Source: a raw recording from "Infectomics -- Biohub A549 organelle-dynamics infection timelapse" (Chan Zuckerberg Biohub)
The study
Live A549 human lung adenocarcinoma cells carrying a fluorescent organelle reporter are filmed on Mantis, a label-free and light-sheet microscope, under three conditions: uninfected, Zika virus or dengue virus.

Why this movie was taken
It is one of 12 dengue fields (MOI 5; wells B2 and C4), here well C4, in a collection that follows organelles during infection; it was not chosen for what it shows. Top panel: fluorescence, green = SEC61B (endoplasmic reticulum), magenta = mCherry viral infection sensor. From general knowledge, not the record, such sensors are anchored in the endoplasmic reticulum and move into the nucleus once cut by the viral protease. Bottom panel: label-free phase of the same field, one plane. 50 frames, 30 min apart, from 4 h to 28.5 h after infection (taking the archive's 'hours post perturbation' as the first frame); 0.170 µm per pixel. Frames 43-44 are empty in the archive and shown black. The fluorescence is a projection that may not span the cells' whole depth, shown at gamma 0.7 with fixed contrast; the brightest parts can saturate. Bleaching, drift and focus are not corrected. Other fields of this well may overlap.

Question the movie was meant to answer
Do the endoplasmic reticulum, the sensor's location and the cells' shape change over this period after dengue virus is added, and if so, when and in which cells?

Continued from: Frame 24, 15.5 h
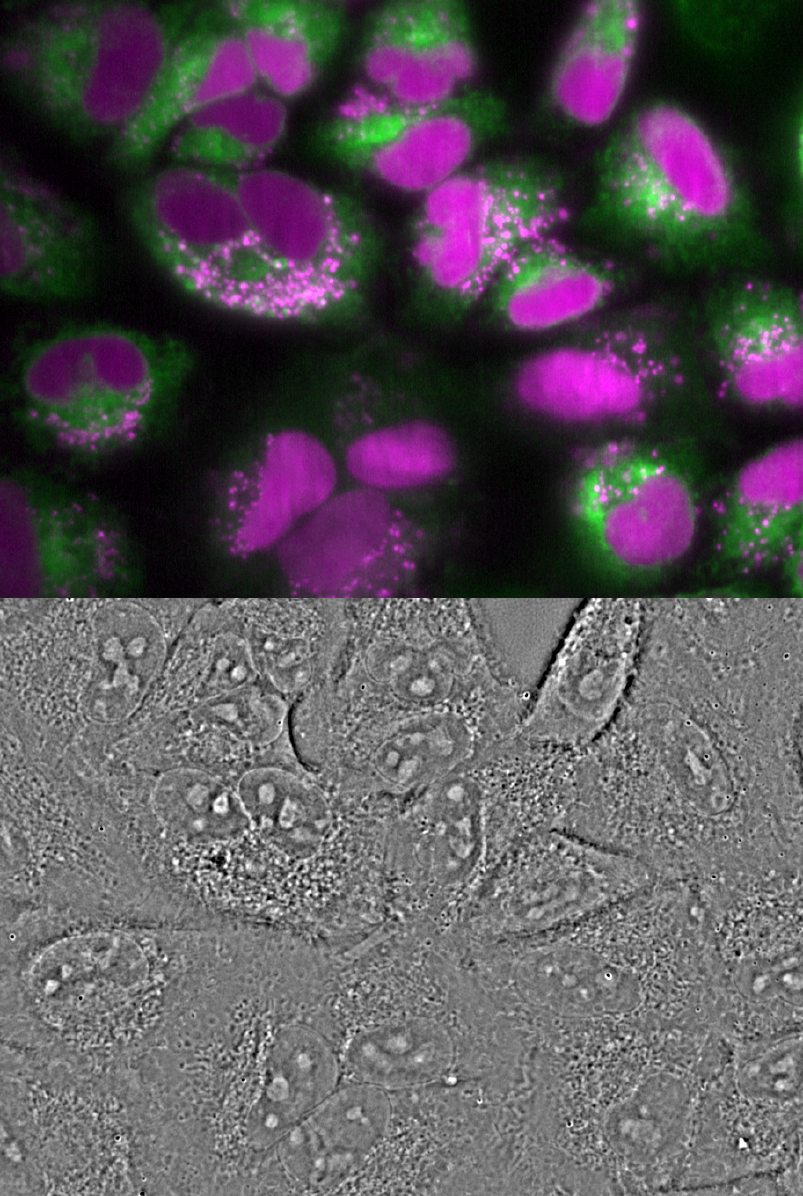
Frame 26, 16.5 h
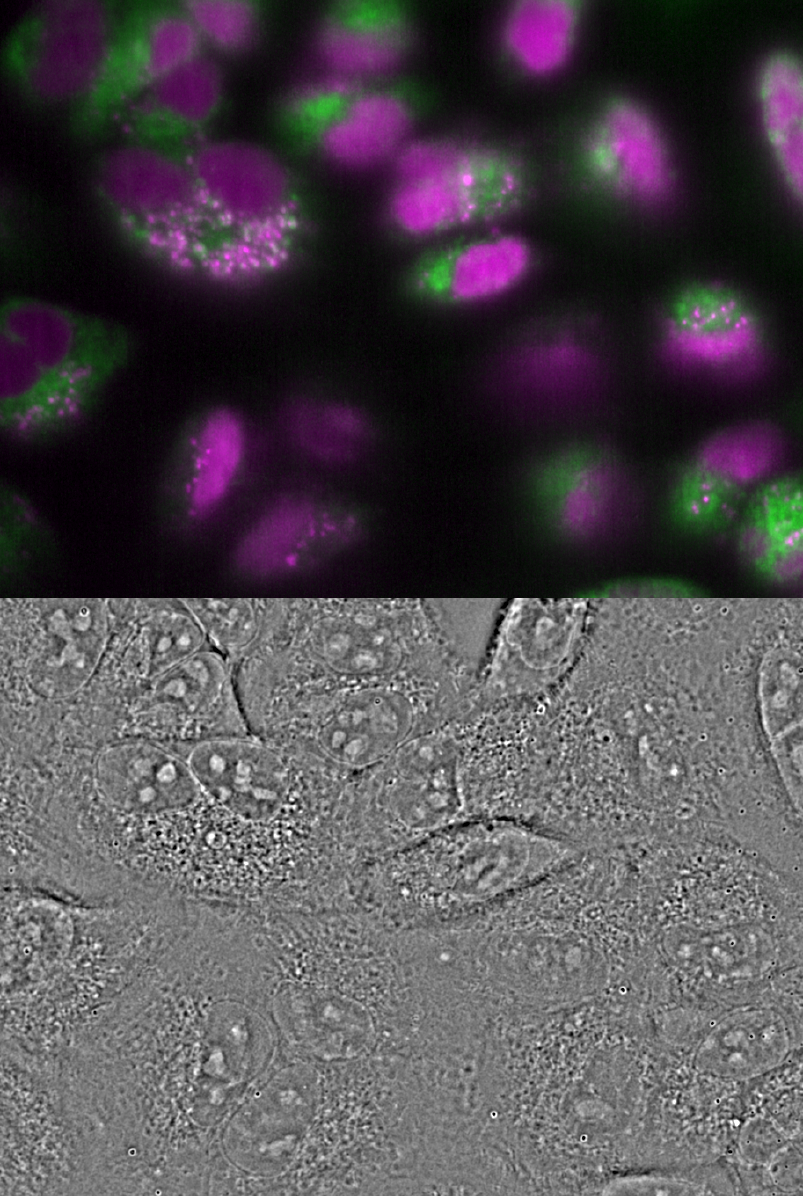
The cells show no sign of sudden sensor loss or ER collapse. Between 16.0 and 16.5 h, SEC61B and mCherry fade and blur together, most strongly in flat, spread cells such as the one below the migrating cell's lower daughter. Their nuclei and nucleoli nevertheless remain intact in phase, so a focal shift toward thicker cell regions is the likelier cause, and brightness cannot be compared across this step.

The lower daughter does change shape: by 16.0 h it has drawn in from a triangle to a lens-shaped cell with steep edges, and it keeps that shape at 16.5 h. Cortical contraction or partial loss of adhesion could explain this. Its nucleus stays intact and mCherry-filled, with SEC61B gathered at one end, so neither mitosis nor death is evident.

The binucleate cell's granular, punctum-rich cytoplasm also stays visible, suggesting that it bulges upward, and a round body, probably a vacuole, appears there by 16.0 h. Its nuclei are still dimmer than most at 16.0 h but have not stopped brightening, as slow cleavage would predict.

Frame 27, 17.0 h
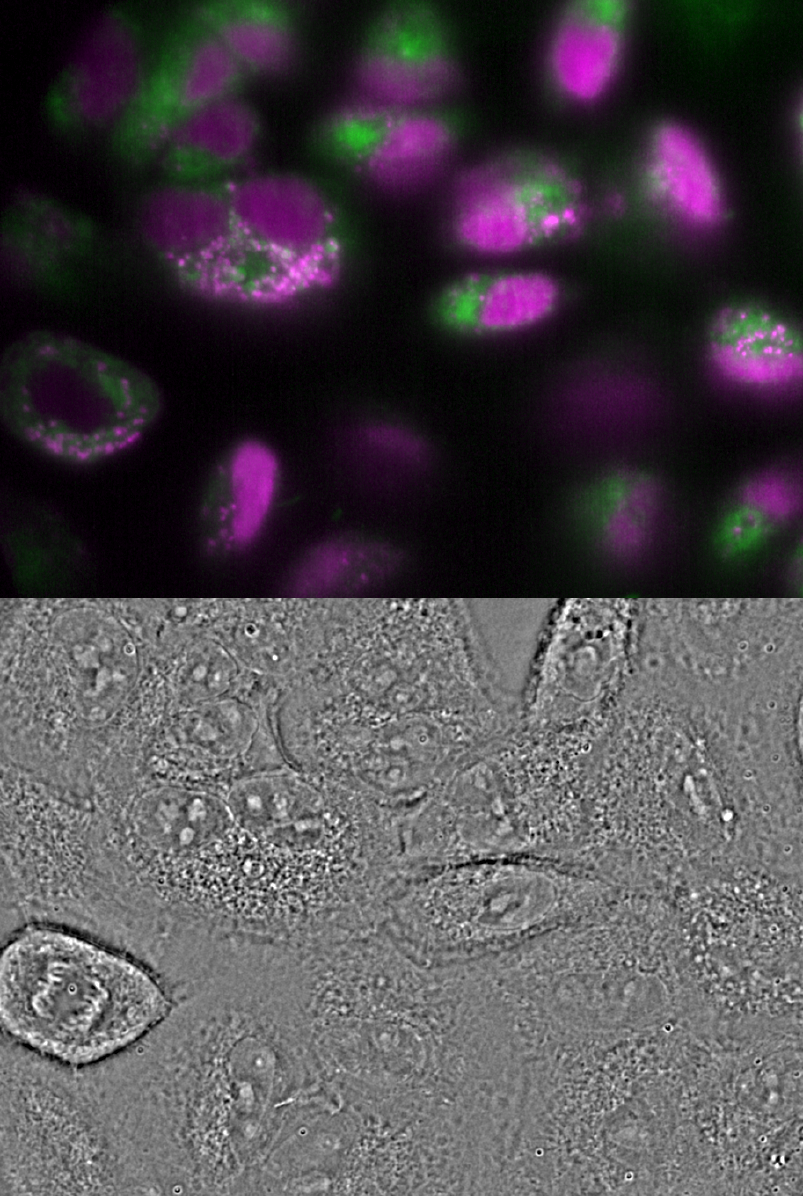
The cell at the left edge enters mitosis. At 16.5 h it was spread, with an indented nucleus and mCherry puncta gathered on one side. By 17.0 h it has contracted into a steep-edged body, its nuclear outline is gone, and phase shows lumpy material, probably condensed chromosomes, in two irregular bands around a clearer centre. That could be a prometaphase ring or early anaphase. SEC61B and the puncta now form a peripheral ring around a dark middle, as expected when a spindle excludes ER and vesicles. This organised layout makes death unlikely, although no daughters are visible yet. Its nucleus was only modestly mCherry-positive, so its daughters will again test mitotic mixing against new cleavage.

The migrating cell's lower daughter stays lens-shaped, with an intact, mCherry-filled nucleus and SEC61B at one end. The binucleate cell's nuclei remain relatively dim, and its probable vacuole persists among puncta. Neighbours show no clear ER collapse; small brightness differences remain confounded by focus.

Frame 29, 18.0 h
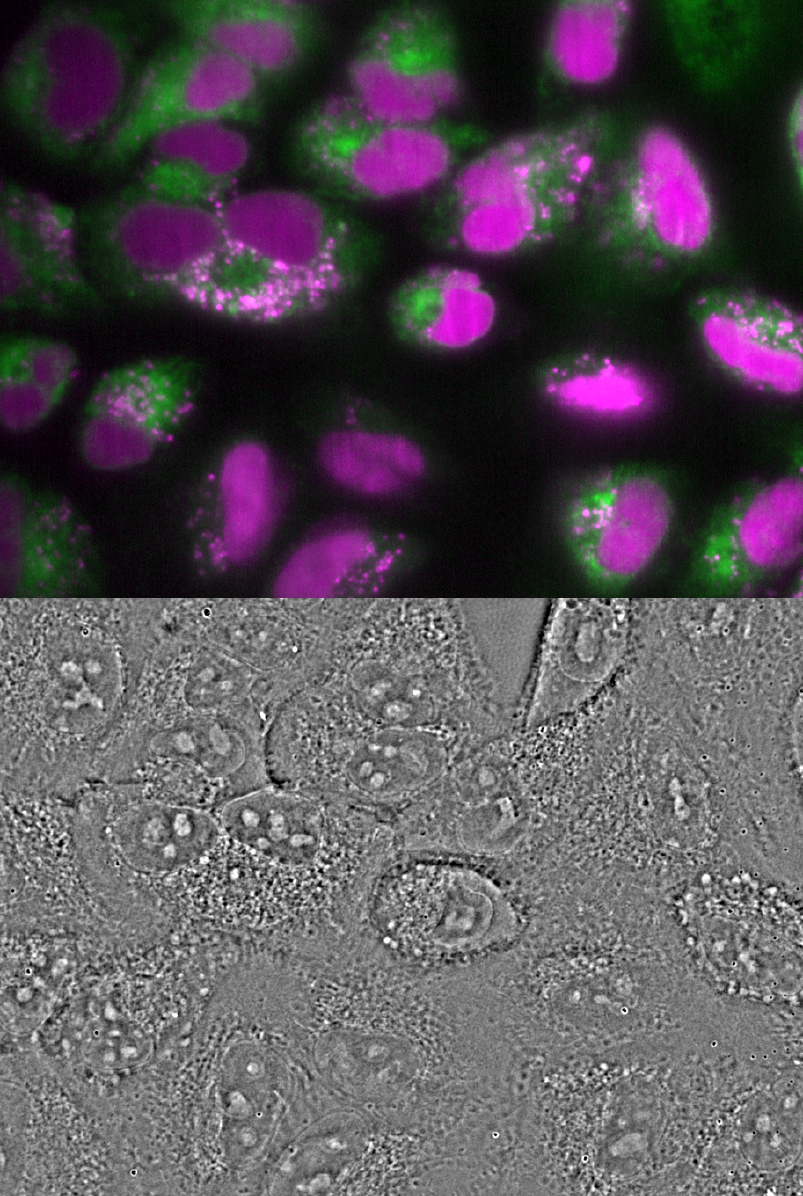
The left-edge cell completes mitosis, so the 17.0 h doubt about daughters can be dropped. By 17.5 h two daughters with puncta and SEC61B-rich cytoplasm have replaced it, already with discrete nuclear regions, and by 18.0 h they have flattened, with clear nucleoli. Their nuclear mCherry remains modest, like their mother's, so mitotic mixing does not by itself give the strong signal seen in some neighbours, although import may still be incomplete.

The migrating cell's lower daughter contracts further, from a lens to a compact oval. Its mCherry-filled nucleus is rounder and notched, but still bounded. Born about 7 h ago, it is probably losing adhesion or stressed rather than entering mitosis; viral damage is possible but unproven. The cell above it has a more deeply lobed nucleus, with one lobe brighter.

Flat cells regain bright nuclei, supporting focus as the cause of the earlier fade, but their thin cytoplasm still shows little SEC61B, so the ER there cannot yet be judged. The binucleate cell's nuclei are still dimmer than most, yet clearly above their early level, which fits slow cleavage.

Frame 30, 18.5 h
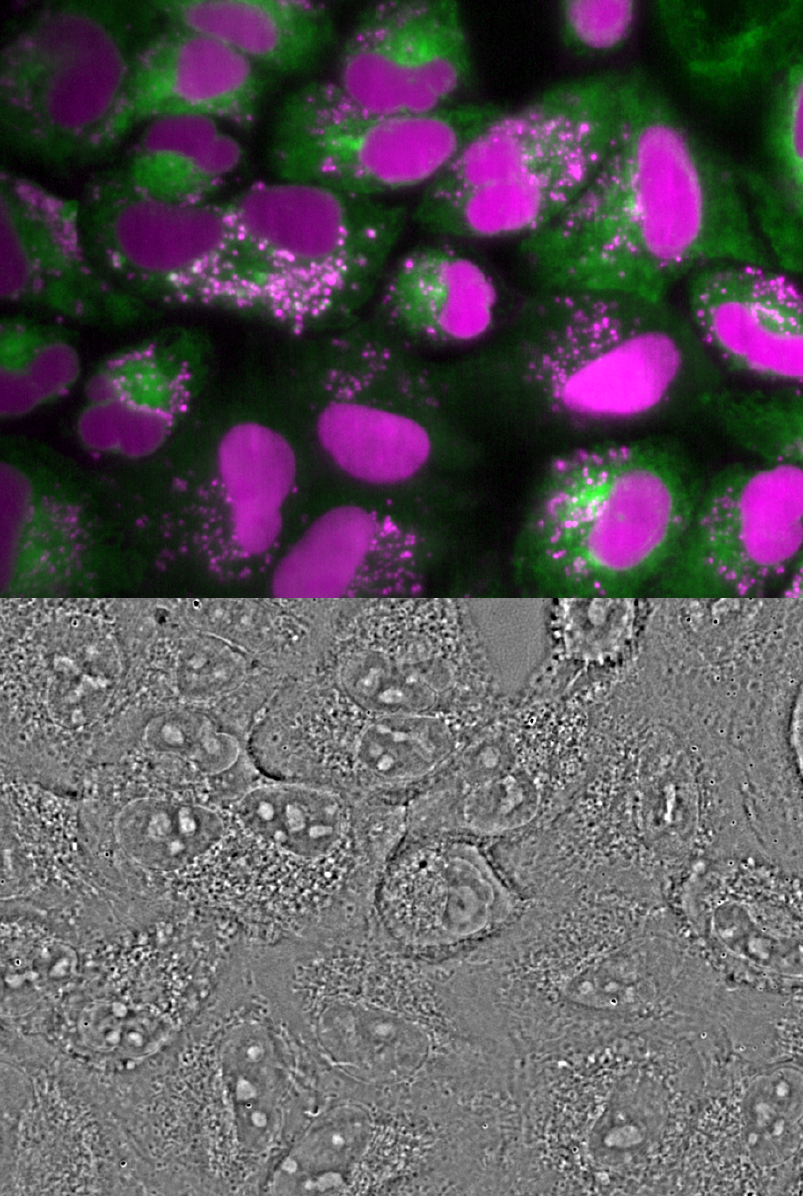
The two daughters of the migrating cell go in opposite directions. The lower one stops contracting and re-anchors: its compact oval gains pointed corners against its neighbours, so terminal rounding looks less likely. Its mCherry-filled nucleus is kidney-shaped around an SEC61B-rich area. The cell at the gap edge, probably its sister, pulls in sharply, leaving a ragged border with short fibres. Its nuclear mCherry is still compact, so mitosis or death is not shown.

Thin cytoplasm now shows continuous SEC61B and scattered puncta, but this abrupt, field-wide gain is mainly focal.

With flat nuclei now well resolved, the binucleate cell's pair is still dimmer than most, supporting a real difference between cells. Several nuclei curve around ER or puncta, most clearly at the right edge. In other work, flaviviruses concentrate host ER into replication compartments beside the nucleus (PMC10754076), which might press on it. But dim nuclei are notched here too, and some nuclei in uninfected wells curve around ER-rich cytoplasm, so an ordinary perinuclear organelle cluster, crowding or cytoskeletal tension remains plausible.

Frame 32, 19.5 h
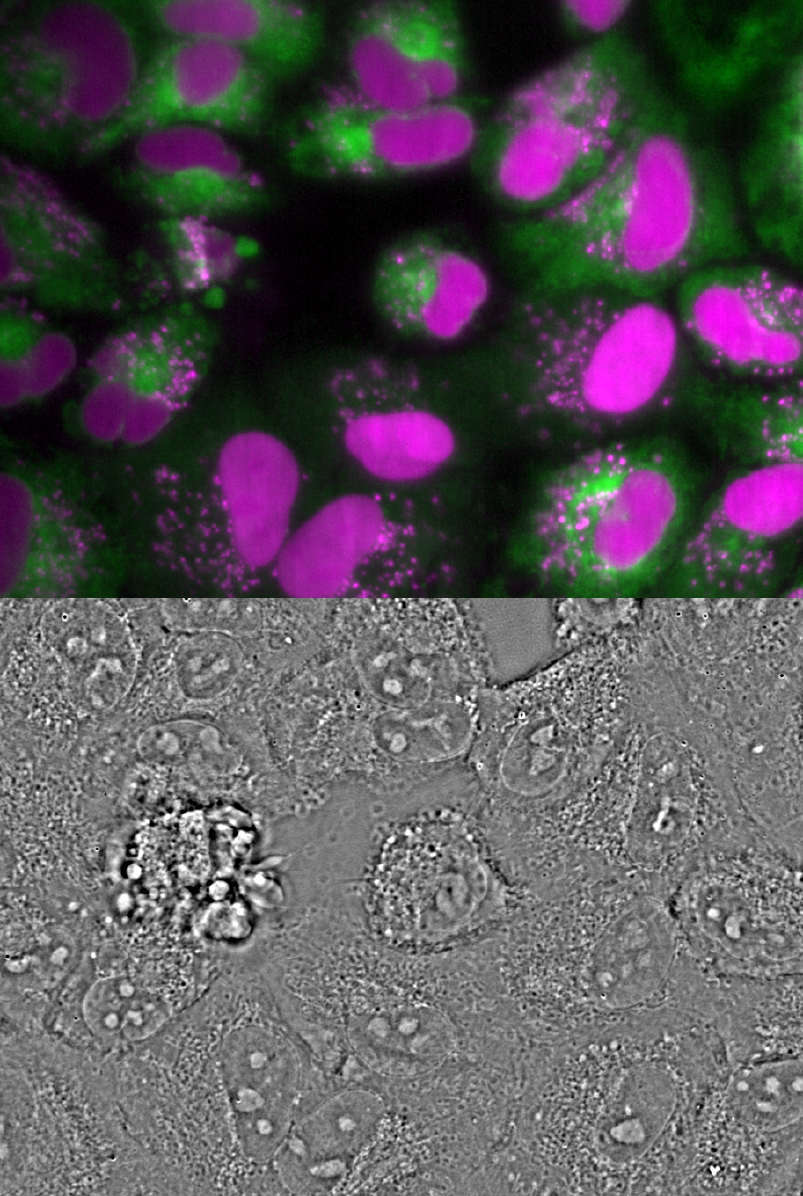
The binucleate cell dies abruptly. At 19.0 h it is still spread, with two bounded nuclei, nucleoli and abundant puncta. By 19.5 h it has torn away from its neighbours and collapsed into a blebbing mass, leaving bare substrate. SEC61B is reduced to isolated blobs, and both mCherry-containing nuclei are gone. Apoptosis would explain the blebbing. The lost fluorescence suggests membrane rupture and leakage, although part of the mass may lie above the imaged depth. Mitosis is unlikely, because no organised chromosomes or ER ring remain. Its nuclei had brightened five- to eightfold since 8.5 h, so it was probably infected, but they were still dimmer than those of most neighbours, which survive. Sensor strength therefore does not predict which cell dies first; infection, its abnormal ploidy or another stress could be responsible.

The migrating cell's lower daughter is again compact and rounded beside the new gap, so its re-anchoring at 18.5 h was only partial, yet its nucleus stays intact and mCherry-filled. The cell above it smooths its lobed nucleus into an oval, supporting reversible mechanical deformation.

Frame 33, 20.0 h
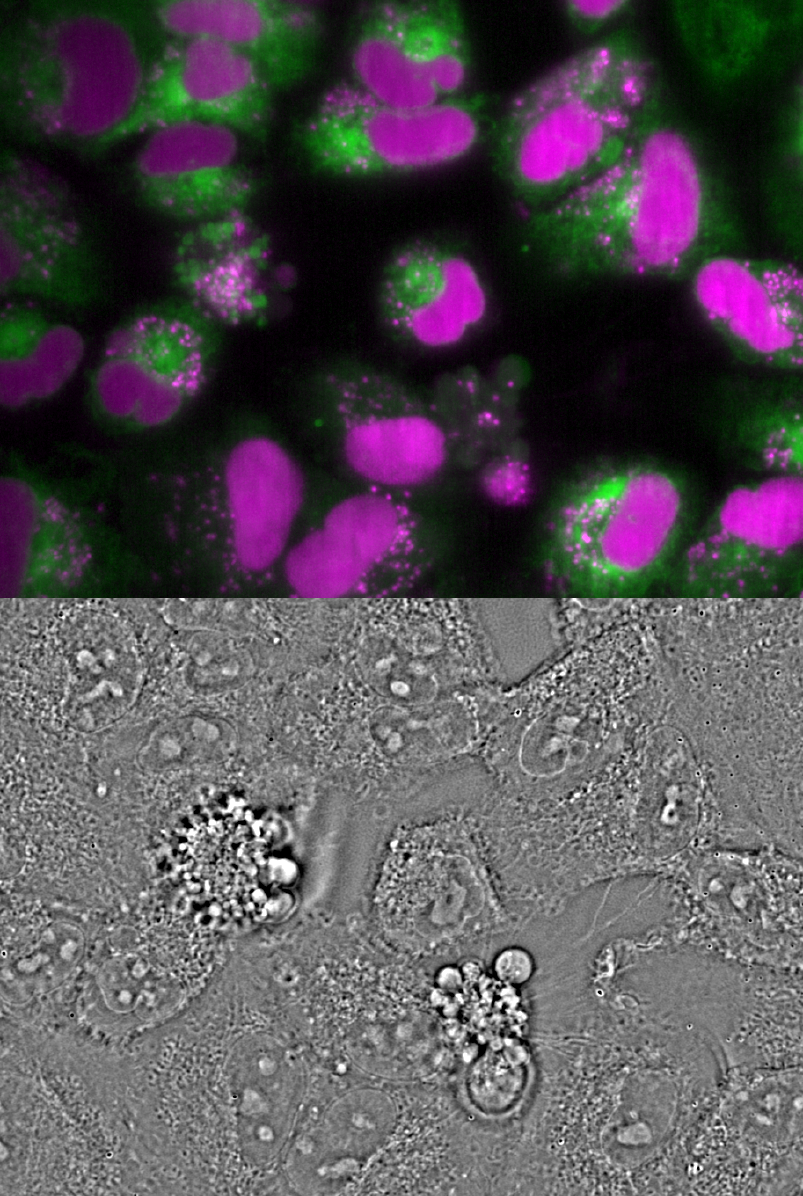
A second cell dies, and this one had the brightest mCherry-filled nucleus in the field. It was born in the 6.5 h division of the large cell beside the gap, and its nuclear signal had climbed ever since. At 19.5 h it was flat, with a smooth oval nucleus and nucleoli. By 20.0 h it has collapsed toward its left-hand neighbours, leaving bare substrate and thin retraction fibres. Its remains are a cluster of blebs with faint SEC61B, scattered puncta and one rounded mCherry-containing body, possibly a nuclear fragment. Apoptosis fits best: contraction and blebbing, with nuclear mCherry dispersed or leaked. Virus-induced death is plausible here, but the much dimmer binucleate cell died first, so the two deaths need not share a cause. The 19.5 h contrast with surviving bright neighbours no longer holds.

The binucleate cell's remains compact into a granular ball where SEC61B and puncta are visible again, so part of their earlier loss was probably depth, not leakage. The migrating cell's lower daughter survives between the two gaps, more angular and with a deeply notched nucleus.

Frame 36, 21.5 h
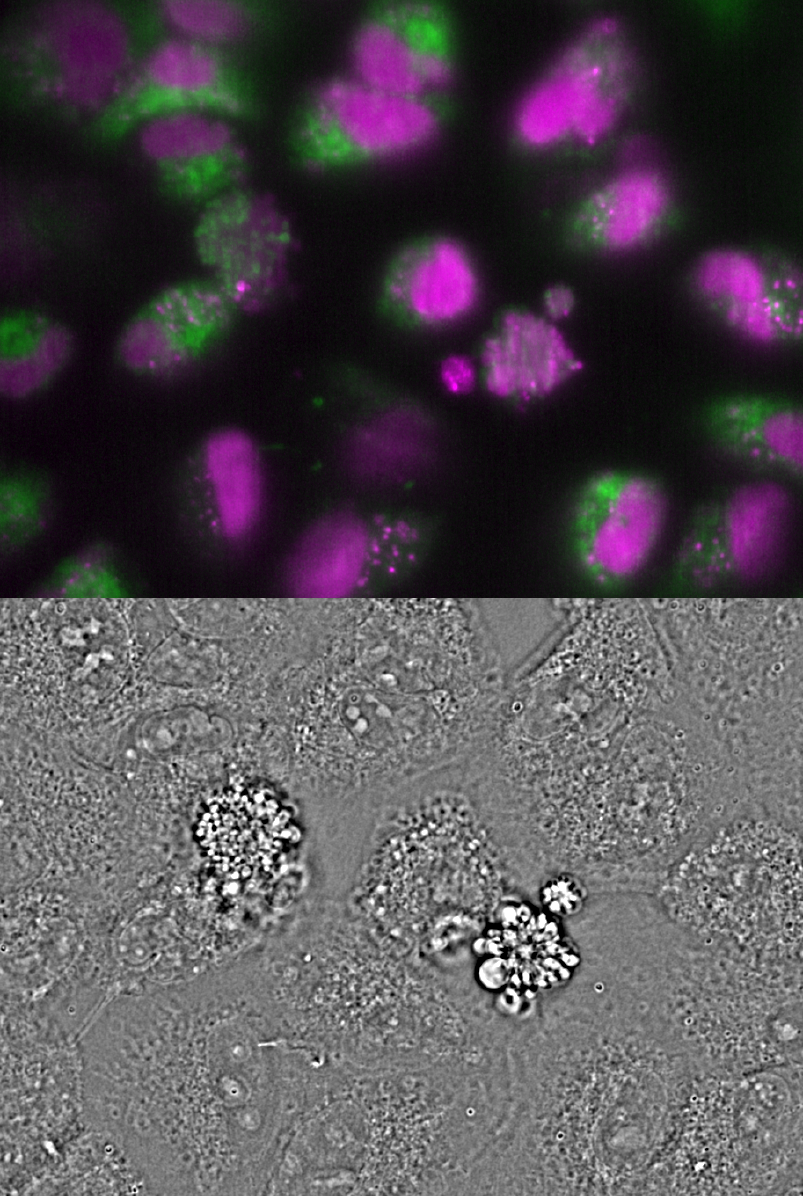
Death and division now run side by side. The second dying cell keeps fragmenting: its collapsed body is a cluster of blebs at 20.5 h, and by 21.5 h smaller bodies lie beside it, one rich in mCherry. mCherry and SEC61B are intermixed through the remains with no nucleus, consistent with apoptotic dismantling. Because mCherry is clearly retained, the leakage considered at 20.0 h was at most partial; depth or regrouping of fragments explains the signal better. The binucleate cell's remains lose most visible puncta while SEC61B stays as coarse granules.

At the lower left edge, a cell with an mCherry-filled nucleus at 20.0 h loses that compartment by 20.5 h, and two SEC61B-ringed bodies with darker centres replace it at 21.0 h. This is probably mitosis, so nuclear mCherry still does not exclude division.

The migrating cell's lower daughter survives, compact and mCherry-filled. Flat nuclei appear to shrink or fade, but phase also loses nuclear outlines, so a focal shift upward is likelier than sensor loss or ER collapse.

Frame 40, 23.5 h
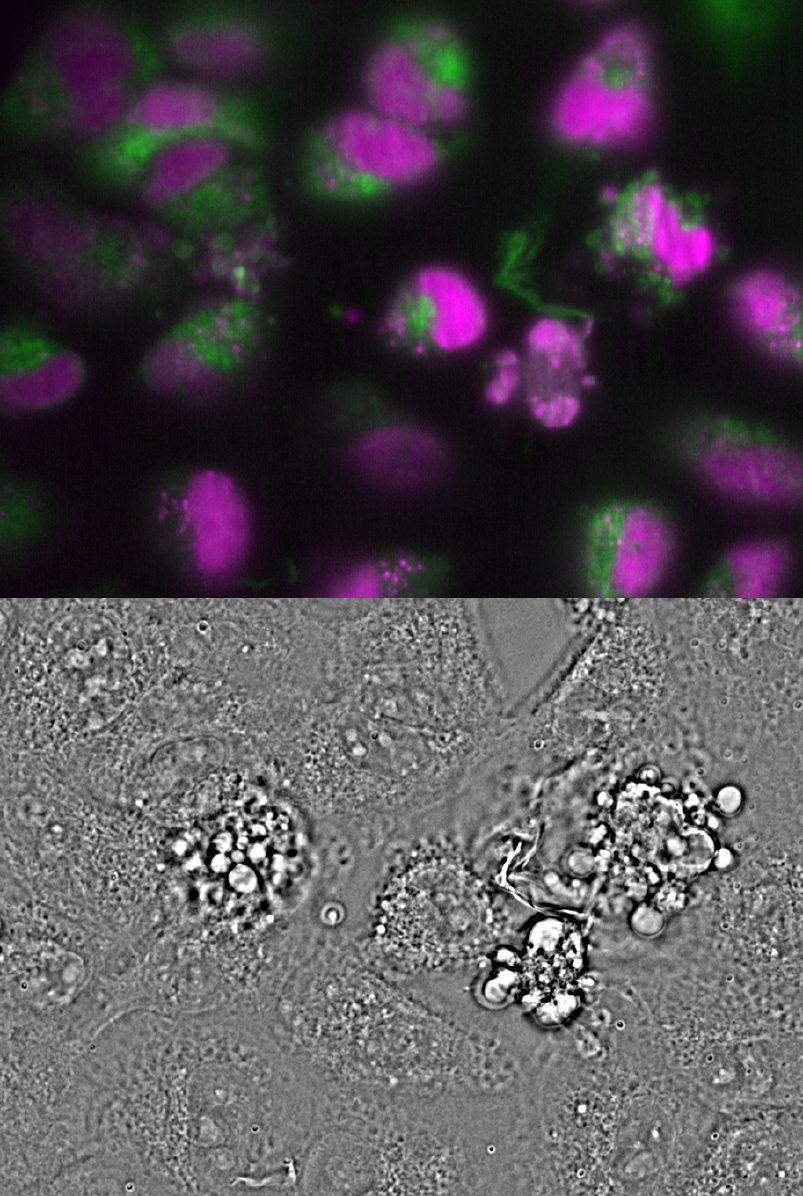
A third cell dies, a neighbour of the second with an equally clear mCherry-filled nucleus. At 23.0 h it is still spread around a smooth nucleus. By 23.5 h it has collapsed into blebs, its SEC61B broken into small vesicles around the margin, while mCherry stays concentrated in a notched, brighter body. This looks like early apoptosis: actomyosin contraction and ER fragmentation have begun before the nucleus disperses. Two of the three dead cells had strong nuclear mCherry, which fits virus-induced death, but other bright cells survive. The crumpled SEC61B-channel strand beside it is probably drifting debris, not ER.

The second cell's remains extend beaded processes and shed fragments by 22.5-23.0 h, then compact, still retaining mCherry. The binucleate cell's remains swell into larger vesicles by 23.5 h and lose fluorescence, perhaps through secondary membrane rupture.

The migrating cell's lower daughter survives, its bright nucleus curved around an SEC61B-rich patch. Flat nuclei dim at 22-22.5 h and recover by 23 h, supporting focus over sensor loss.

